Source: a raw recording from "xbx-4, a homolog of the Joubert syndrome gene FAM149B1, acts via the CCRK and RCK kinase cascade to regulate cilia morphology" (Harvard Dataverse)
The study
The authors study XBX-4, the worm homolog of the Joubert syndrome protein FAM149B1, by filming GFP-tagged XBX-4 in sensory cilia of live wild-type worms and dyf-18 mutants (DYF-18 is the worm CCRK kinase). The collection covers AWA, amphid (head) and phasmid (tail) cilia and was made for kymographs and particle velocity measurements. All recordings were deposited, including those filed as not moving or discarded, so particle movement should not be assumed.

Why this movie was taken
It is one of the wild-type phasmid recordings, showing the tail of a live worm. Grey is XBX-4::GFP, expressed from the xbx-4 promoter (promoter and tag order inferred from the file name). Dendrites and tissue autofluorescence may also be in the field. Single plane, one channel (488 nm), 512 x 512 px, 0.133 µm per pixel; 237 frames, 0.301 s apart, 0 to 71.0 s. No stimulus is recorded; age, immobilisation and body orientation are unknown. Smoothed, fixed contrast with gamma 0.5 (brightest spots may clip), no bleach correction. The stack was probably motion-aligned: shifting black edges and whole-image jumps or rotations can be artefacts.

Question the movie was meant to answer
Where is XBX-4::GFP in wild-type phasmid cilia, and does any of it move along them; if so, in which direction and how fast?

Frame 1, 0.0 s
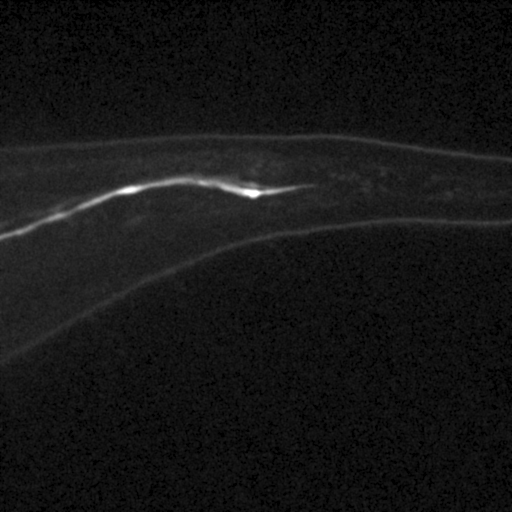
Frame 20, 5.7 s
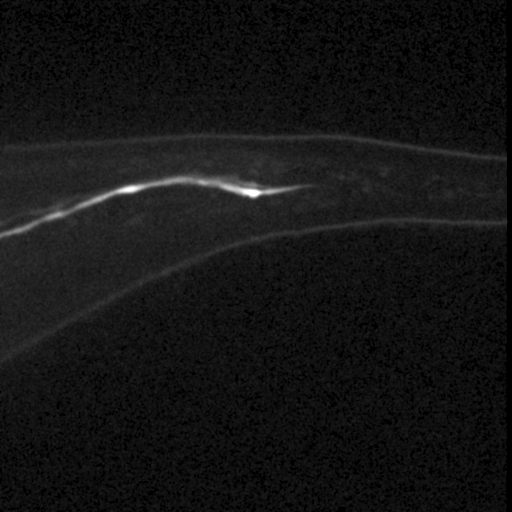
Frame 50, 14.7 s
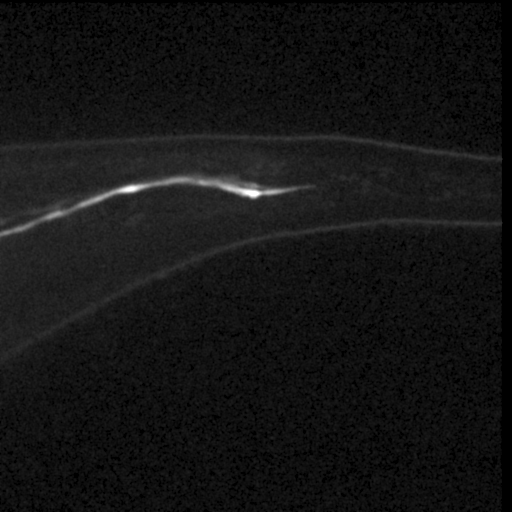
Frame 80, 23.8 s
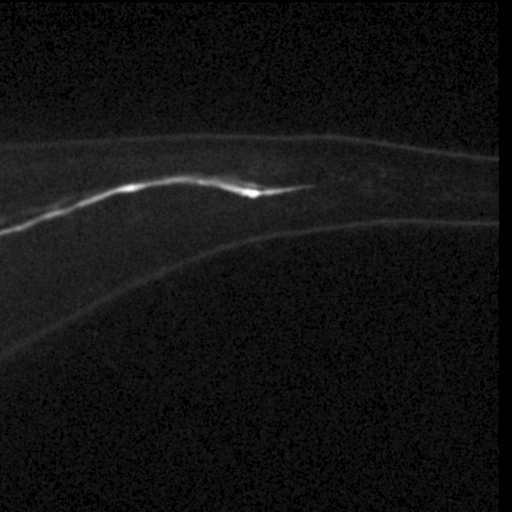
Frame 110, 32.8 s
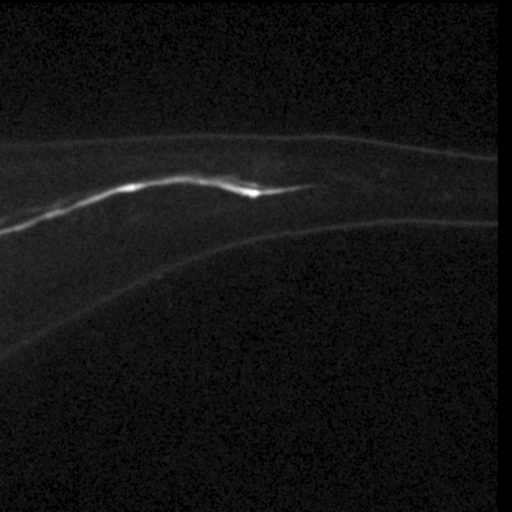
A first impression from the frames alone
XBX-4 moves toward the tip and speeds up along the cilium. The notes follow an enriched stretch of XBX-4::GFP (15 to 23 s) and a depleted stretch (61 to 70 s). Both move tipward, at about 0.5 µm/s in the first micrometres and about 0.9 to 1.0 µm/s in the outer part. In other C. elegans work, a rise of this kind accompanies the handover from kinesin-II to OSM-3, so IFT trains are the simplest carrier. The slow inner speed lies nearer kinesin-II acting alone than a full mixed-motor train, so XBX-4 may ride preferentially on kinesin-II-rich trains near the base; that is a guess. It would be informative because the deposit pairs XBX-4 with the kinase DYF-18/CCRK, and kinases of this pathway affect how the IFT kinesins are used in other work. The contact sheets are too widely spaced to show the waves directly, so this rests on the frame-by-frame readings in the notes.

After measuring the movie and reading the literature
A cilium protein speeds up beyond the base
In 3 of 5 tail cilia (pairs) measured in normal worms, the Joubert-syndrome protein XBX-4 moves toward the tip more slowly near the base than a few micrometres farther out, as already known for the cilium's transport trains and their cargo.

What could not be tested comes first: nothing in these movies marks the transport trains, their motors or the transition zone, and the source paper could not be opened. The cause below is inference.

What is seen is tipward movement of XBX-4 along the phasmid cilium. In the kymograph, bands run from base to tip and gain speed; the dark band at 61-70 s is the clearest. Because the whole cilium flickers together, I measured only the excess of tipward over baseward order. Speed is 0.44 µm/s in the inner 0.6-2.6 µm, 0.65 in the middle and about 0.8 (0.65-1.18) farther out. Constant-speed simulations did not produce such a rise in 60 runs, although the simulated signal was somewhat too strong in the outermost window. Re-registration and filter settings make no difference. Tilt is unlikely, as ridge width stays constant.

Of five wild-type cilia in four movies, three show the inner-to-middle rise: this one, wt_199 (0.74 to 1.05) and the upper cilium of wt_196 (0.33 to 0.59). Two were too weak to test. I claim no more than that. Continued acceleration to the tip is weaker: significance fades outward (p 0.05, then 0.13), it leans partly on the last 13 s, and the two other movies do not show it near the tip. Other results against a simple picture: one of four traced bands slowed outward and one was untraceable; held-out fits favoured a speed step clearly only in main and wt_199; and one dendrite stretch in this movie has tipward motion of similar strength at about 1 µm/s, perhaps real dendritic transport.

The simplest cause is intraflagellar transport. In the same neurons, IFT subcomplexes cross the transition zone at about 0.4 µm/s and then speed up, OSM-3 gradually replaces kinesin-II, and OCR-2 goes from about 0.5 to over 1 µm/s. So the first reader's main idea is well supported though unproven. The guess that XBX-4 prefers kinesin-II-rich trains is unnecessary, because train components in general are that slow near the base.

The dataset record shows that the authors measured XBX-4 velocities; only the dependence on position might be additional. One dyf-18 movie stays near 0.4 µm/s, but its interval allows a normal rise and the other mutant was unmeasurable. This is a new example of known behaviour. Co-filming XBX-4 with IFT and transition-zone markers, in motor mutants and more dyf-18 animals, would decide the cause.

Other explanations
1. XBX-4 prefers kinesin-II-rich trains near the base (first reader's guess). For: inner speed 0.44 µm/s. Against: IFT subcomplexes and IFT dynein all share about 0.4 µm/s in the transition zone, so speed does not single this out. Not testable here. 0.06.
2. Foreshortening by a tilted inner cilium. For: single plane. Against: needs about 58 degrees and about 3 µm of depth (my arithmetic), yet ridge width is constant at 0.60 µm from 0.6 to 4.5 µm; the rise recurs in worms lying in other orientations. 0.04.
3. Drift, flicker or analysis bias. For: whole-cilium flicker is strong, and one dendrite window shows comparable tipward excess. Against: same result without re-registration, constant-speed simulations stay flat, five of six dendrite windows in wt_199 and wt_196 have p 0.25 or more and none is below 0.15. The dendrite signal may be real transport: IFT proteins move toward the base there at 1.74-1.94 µm/s, though mine is slower. 0.03.
4. Overlap of the PHA and PHB cilia in the distal part. For: each value averages a pair. Against: does not readily curve single tracks. As sole cause 0.03.

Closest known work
Nearest: PMC9300729 (passages read). OCR-2 in C. elegans chemosensory cilia: about 0.5 µm/s near the transition zone, rising gradually to over 1 µm/s, matched by its authors to IFT profiles. Same profile; different protein, single-molecule method. Left as new: only that XBX-4 shows it.
PMC11970479 (passages read): IFT-A, IFT-B and BBSome in PHA/PHB, about 0.4 µm/s in the transition zone, then a steep increase. Same neurons; XBX-4 not in the passages read.
PMC11043347 (passages read): kinesin-II, OSM-3, dynein, tubulin in phasmid cilia; trains accelerate as OSM-3 replaces kinesin-II.
PMC5331336 (passages read): position-dependent train speeds in phasmid cilia; transition-zone slowing.
PMC3555962 (abstract opening only): two motors in the middle segment, OSM-3 alone and faster in the distal segment.
PMC13126320 (passages read): xbx-4 behaviour; no transport measurement in the passages seen.
PMC8692433 (source): could not be opened.

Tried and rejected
Plain cross-correlation and plain slanted projection: dominated by zero-lag flicker, no reliable speeds. Step-versus-uniform model: gain small in two movies, negative on average in wt_196 upper, wt_231 and dyf-18_153, so no switch point is claimed. Band tracing: two of four bands did not give usable rising speeds. First registration script failed on an argument; rewritten.
Could processing have made the effect? The kymograph averages 7 px across a single plane after 0.8 px smoothing, with no depth projection; simulations on the same grid with similar smoothing did not create a rise. All frames were used; excerpting matters only for the outermost value.

